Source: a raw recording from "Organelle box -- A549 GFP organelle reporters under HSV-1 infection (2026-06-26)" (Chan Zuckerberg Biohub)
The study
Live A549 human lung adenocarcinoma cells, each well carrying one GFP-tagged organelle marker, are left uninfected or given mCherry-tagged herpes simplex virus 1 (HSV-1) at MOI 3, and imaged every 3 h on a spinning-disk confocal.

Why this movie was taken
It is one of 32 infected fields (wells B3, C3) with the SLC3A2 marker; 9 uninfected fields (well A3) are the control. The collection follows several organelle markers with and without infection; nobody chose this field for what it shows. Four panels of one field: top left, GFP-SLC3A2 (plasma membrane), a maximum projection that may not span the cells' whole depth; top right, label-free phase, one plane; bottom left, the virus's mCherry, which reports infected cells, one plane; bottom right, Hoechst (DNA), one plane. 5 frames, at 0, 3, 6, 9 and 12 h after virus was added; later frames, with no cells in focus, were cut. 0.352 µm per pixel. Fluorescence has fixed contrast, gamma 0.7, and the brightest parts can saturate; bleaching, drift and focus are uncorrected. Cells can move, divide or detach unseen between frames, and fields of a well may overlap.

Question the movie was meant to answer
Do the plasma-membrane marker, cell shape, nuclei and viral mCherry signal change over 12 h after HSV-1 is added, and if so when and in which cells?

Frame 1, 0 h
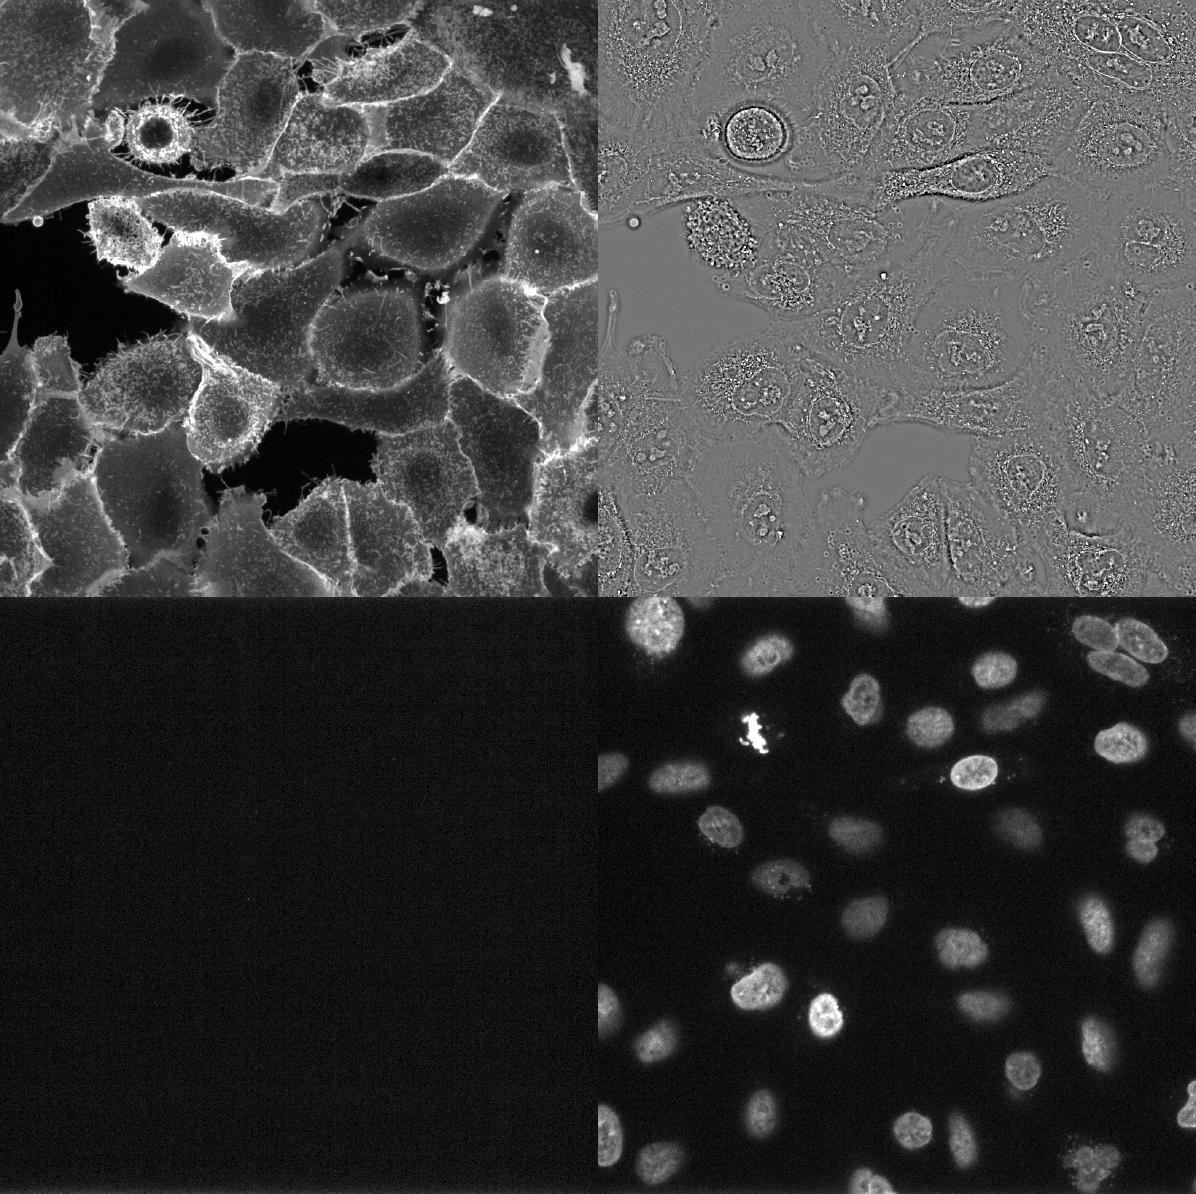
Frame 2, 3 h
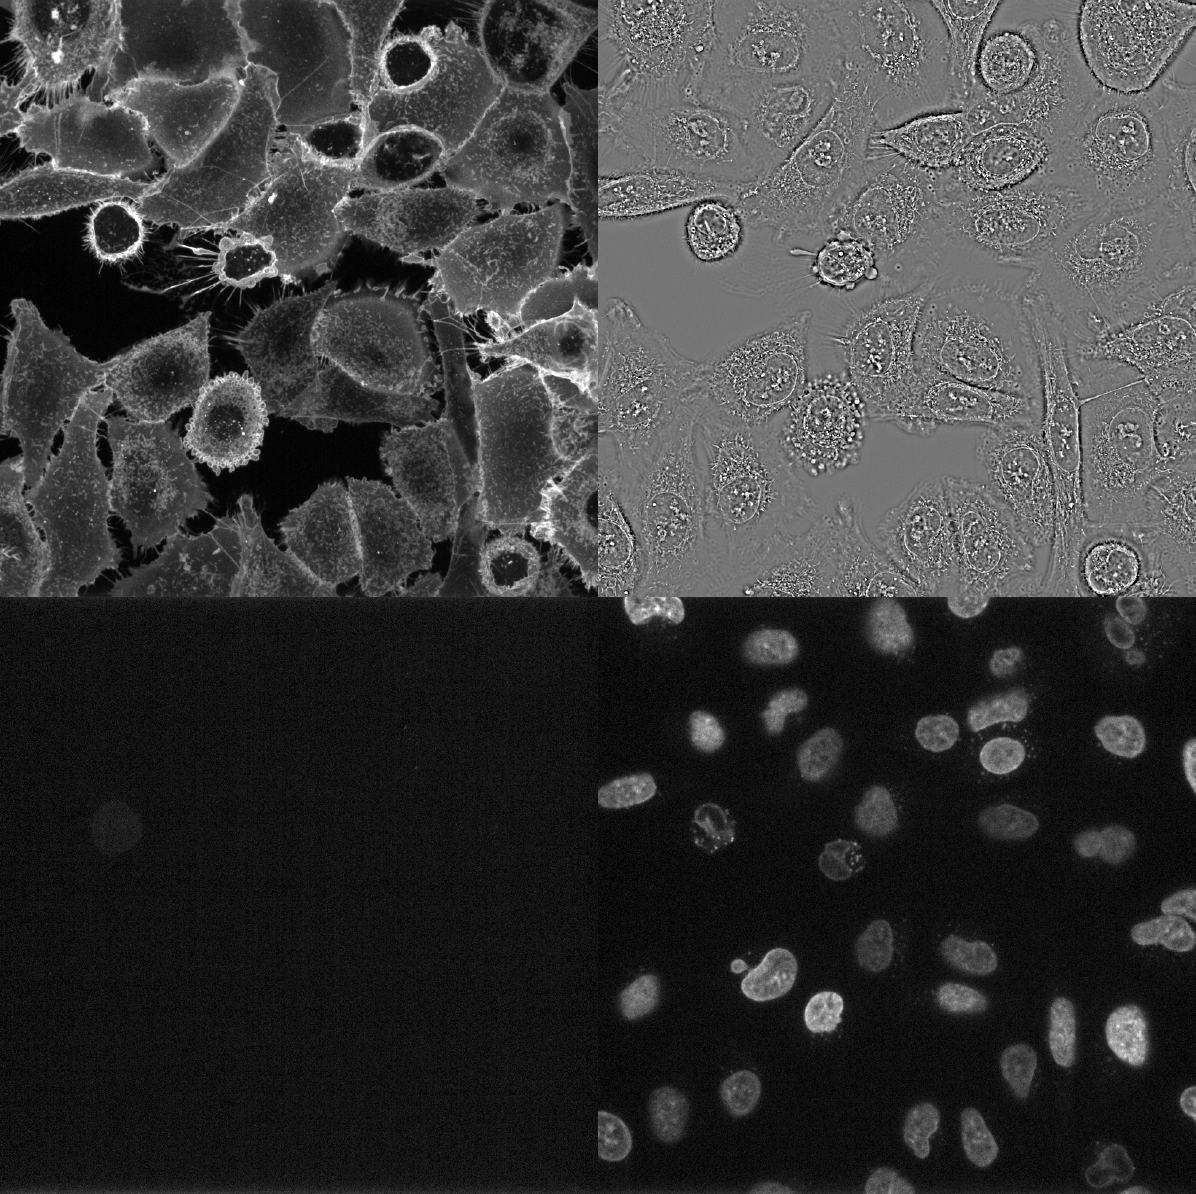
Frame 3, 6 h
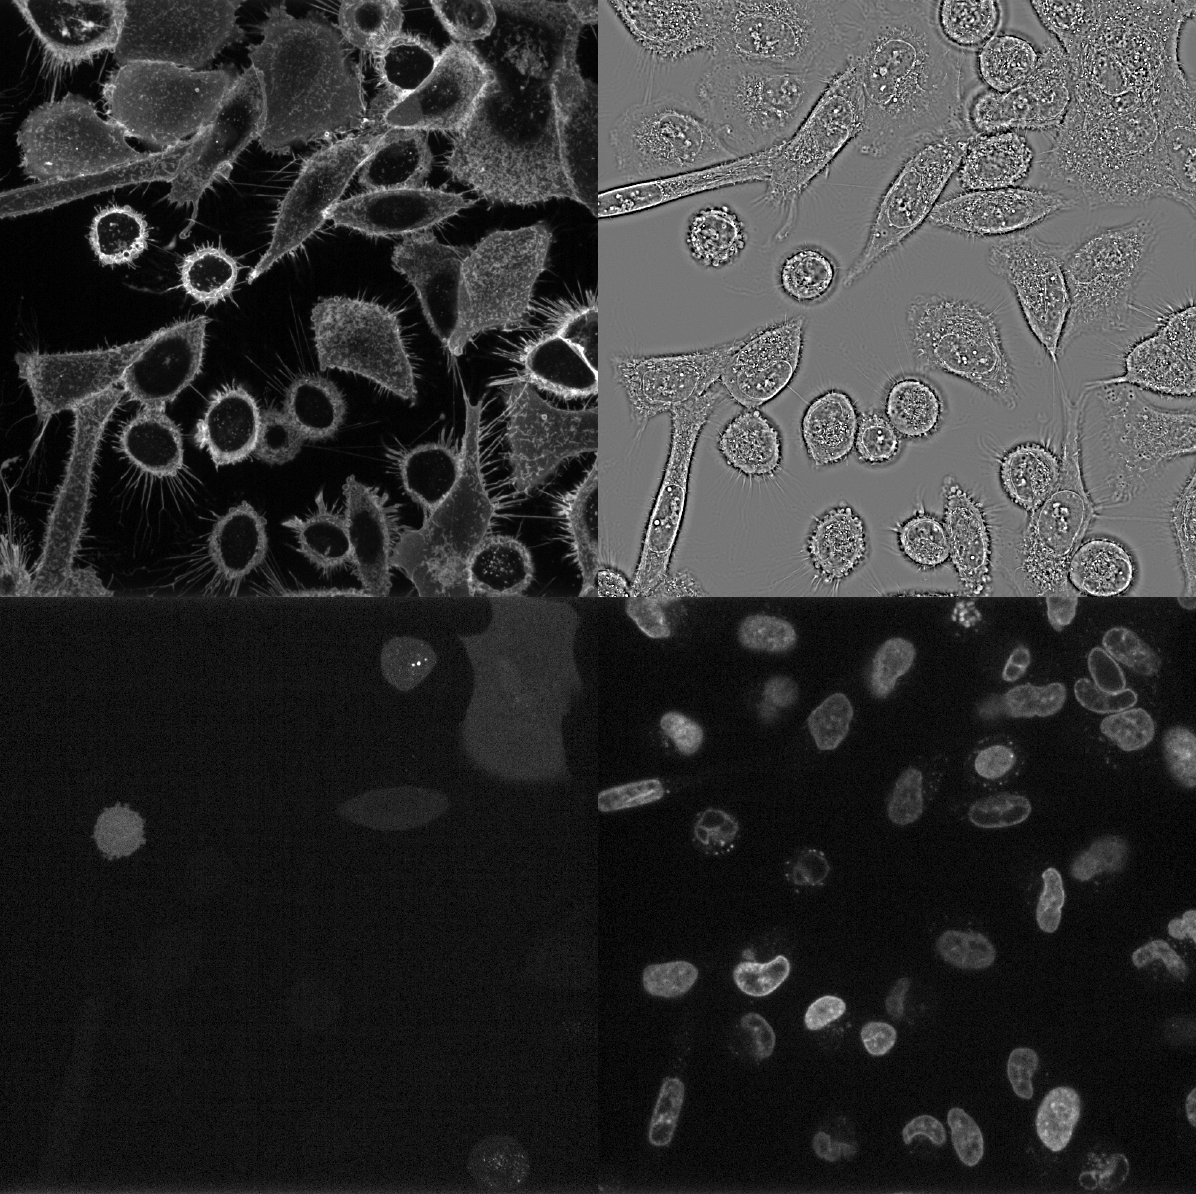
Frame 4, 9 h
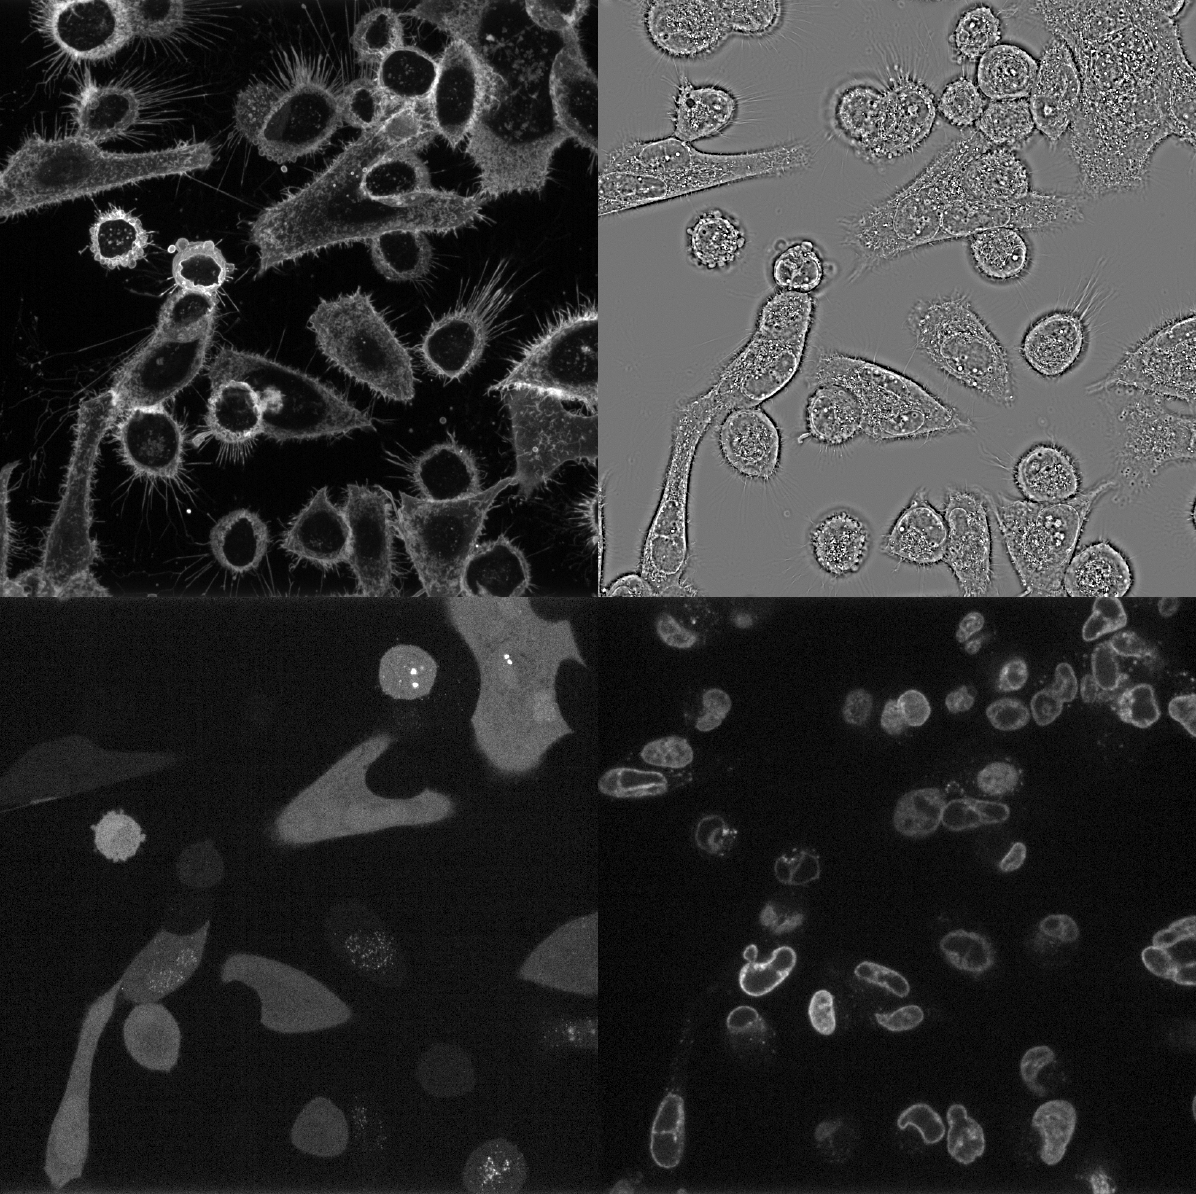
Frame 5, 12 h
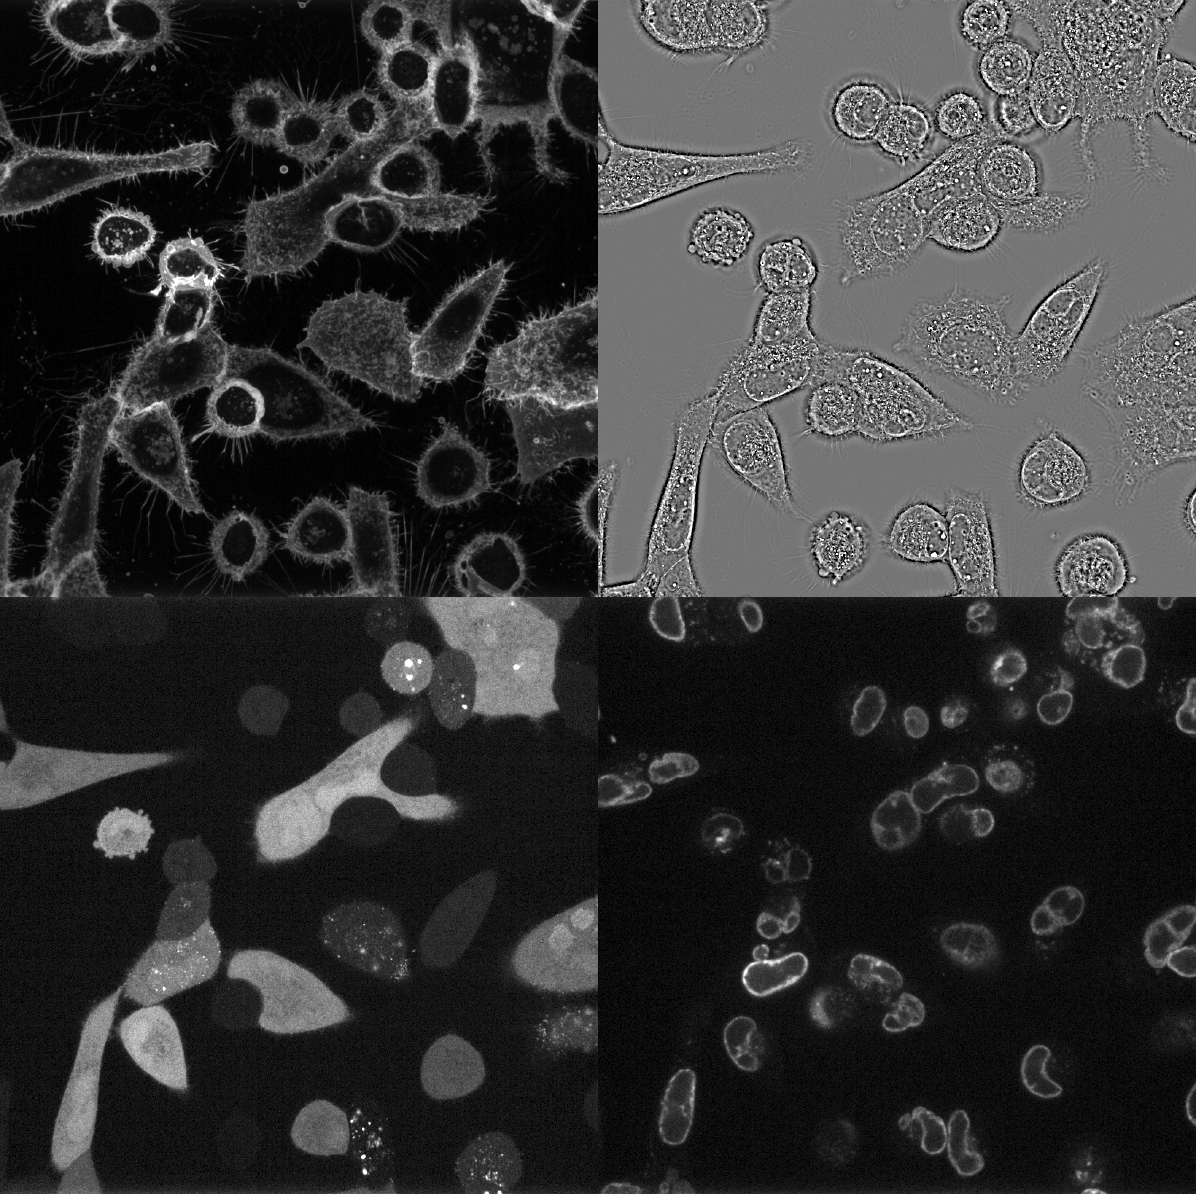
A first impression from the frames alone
Contraction comes before detectable mCherry and is reversible. Seen: by 6 h much of the sheet has contracted while only a minority of cells are mCherry-positive. Many rounded dark cells become faintly positive only by 12 h. The multinucleated cell is domed at 3 h and flat and positive at 6 h. Uninfected fields, per the earlier notes, kept spreading. Inference: an entry-stage or immediate-early signal, or a factor in the inoculum, triggers contraction before the reporter is detectable, and later events allow some recovery. Reporter delay (late promoter, mCherry maturation) could explain part of the order.

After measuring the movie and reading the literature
Infected cells round up before the reporter shows
Lung cells given herpes simplex virus pull in and dome up between about 3 and 6 hours, when 45 of 69 domed nuclei still show no viral red signal, but doming does not predict which cells turn red by 12 hours, and clear re-flattening was seen in only a few cases, two of them looking like fusion with a neighbour.

First, what did not hold. If a cell's own infection made it dome, domed cells should go on to turn red more often than flat neighbours. From 6 to 12 h they do not: 29/32 domed-negative and 19/19 flat-negative nuclei became positive; from 6 to 9 h, 24/34 and 15/25. Only from 3 to 6 h is there a lean, 11/22 against 11/46, p 0.051. And whether viral genes are on before contraction cannot be tested here: there is no immediate-early reporter, inactivated virus or described mock inoculum, and the mCherry promoter is not given.

What is seen is early contraction. In the main field the membrane-covered area falls from 0.90 at 3 h to 0.67 at 6 h and 0.49 at 12 h, with 39 and 38 nuclei at 3 and 6 h. All four infected fields, from two wells, fall between 3 and 6 h; both uninfected fields, from one well, keep spreading.

It runs ahead of detectable mCherry in most domed cells. Averaging mCherry over each nucleus, with a limit set by 430 uninfected measurements, 26 of 27 domed nuclei at 3 h and 45 of 69 at 6 h were negative, and other cut-offs agree. The doming index depends on a GFP projection that may miss the tops of tall cells, so focus could have mimicked it; phase images show the rounding independently, and the area loss does not use the index. The order is not fixed: about five cells were already red at 6 h without meeting the doming criterion, two of them borderline.

Reversibility is weak. Coverage does not return by 18 h. The upper-right multinucleated cell is domed beside a separate flat cell at 3 h; at 6 h their border is gone and one evenly red body holds about four nuclei, which reads as fusion. B3_10 shows a second such event. One single cell clearly re-spreads while turning red, in B3_0. At least four of twelve automatic recovery calls were wrong.

The favoured explanation is ordinary early cytopathic rounding ahead of a slow reporter, about 60%. HCMV rounding from 6 h is stated to need infectious virus and new synthesis (PMC5686157). A factor in the inoculum, about 20%, and an entry signal remain open. The nearest HSV-1 study opened reports shape change from 8-10 h, without ordering it against the reporter (PMC6249643). What is left as new is a count and two apparent fusions, not a mechanism. Virus-free inoculum, inactivated virus and an immediate-early reporter at short intervals would decide.

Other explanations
1) A soluble factor in the inoculum, or the medium change, acts on all cells. For: the 6 to 9 and 6 to 12 h tests show no link between doming and later mCherry. Against: 48/117 nuclei are still not domed at 6 h, contraction continues to 9 h and lasts to 18 h, and the 3 to 6 h test leans the other way. The record describes no mock inoculum. About 20%; not excluded.
2) Entry or tegument signal without new gene expression. For: 26 domed-negative nuclei at 3 h. Against: main step at 3-6 h, late for entry alone; the HCMV parallel. About 15%; not separable here.
3) Imaging artefact: mCherry in one plane, a GFP projection that misses the cell top, gamma display. The dark GFP centre itself comes from the truncated projection, so it marks height, not lost membrane. Focus drift could mimic it, but phase shows rounding too, neighbouring cells in the same frame are flat, other domed cells are bright red in the same plane, and the coverage loss does not use the index. Below 5%.
4) Mitosis: domed cells have interphase nuclei and 19/32 tracked stayed domed for 6 h. Below 3%.
5) For reversibility: fusion or mislinking explains most cases inspected, not the B3_0 cell.

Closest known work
Nearest opened: PMC6249643 (passages). HSV-1-GFP (CMV promoter, MOI 10) in HeLa by label-free tomography; CPE from 8-10 h, at least 10 cells per time. Same: HSV-1 shape change. Differs: sampled at 0 h and then from 8 h, no cell-by-cell order against the reporter. It also cites vaccinia rounding early and flattening late, the same shape sequence in another virus. Left as new: only the count of domed cells below mCherry detection at 3 and 6 h in A549, and two apparent fusions accompanying re-flattening.
PMC5686157 (passages): introduction states HCMV rounding from 6 h needs infectious virus and new synthesis, before viral DNA replication; MCMV M25 drives rounding. Same: early herpesvirus rounding. Differs: betaherpesviruses, no reporter order.
PMC10385634 (passages): HSV-1 ICP4-linked Rap1b activation, raised at 6 h, with actin remodelling in corneal cells. Same window; no rounding order.
PMC5051704 (passages): new protein synthesis in HSV infection within 1-2 h; no cell-shape passage found.
PMC11496782 (passages): Japanese encephalitis virus, not HSV.
PMC8537622 (not opened, abstract only): says fusion by alphaherpesviruses is well studied; its abstract makes no link to re-flattening.

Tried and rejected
My first argument that 29/32 domed-negative nuclei turning positive shows they were the infected cells: dropped, because flat-negative nuclei did so 19/19. Whole-field mCherry pixel fraction: rejected, noise baseline about 0.16 in controls. Sub-threshold mCherry in domed- versus flat-negative nuclei at 6 h: median 0.43 vs 0.26, p 0.079. One flat-positive nucleus discarded as outside any GFP-visible cell. C3_4 re-spreading near 95,70: dropped as clear, since the nucleus may belong to a neighbouring round cell. Phase drift estimates gave spurious large shifts; GFP shifts were at most 4 px. At least 4 of 12 automatic recovery calls rejected by eye.

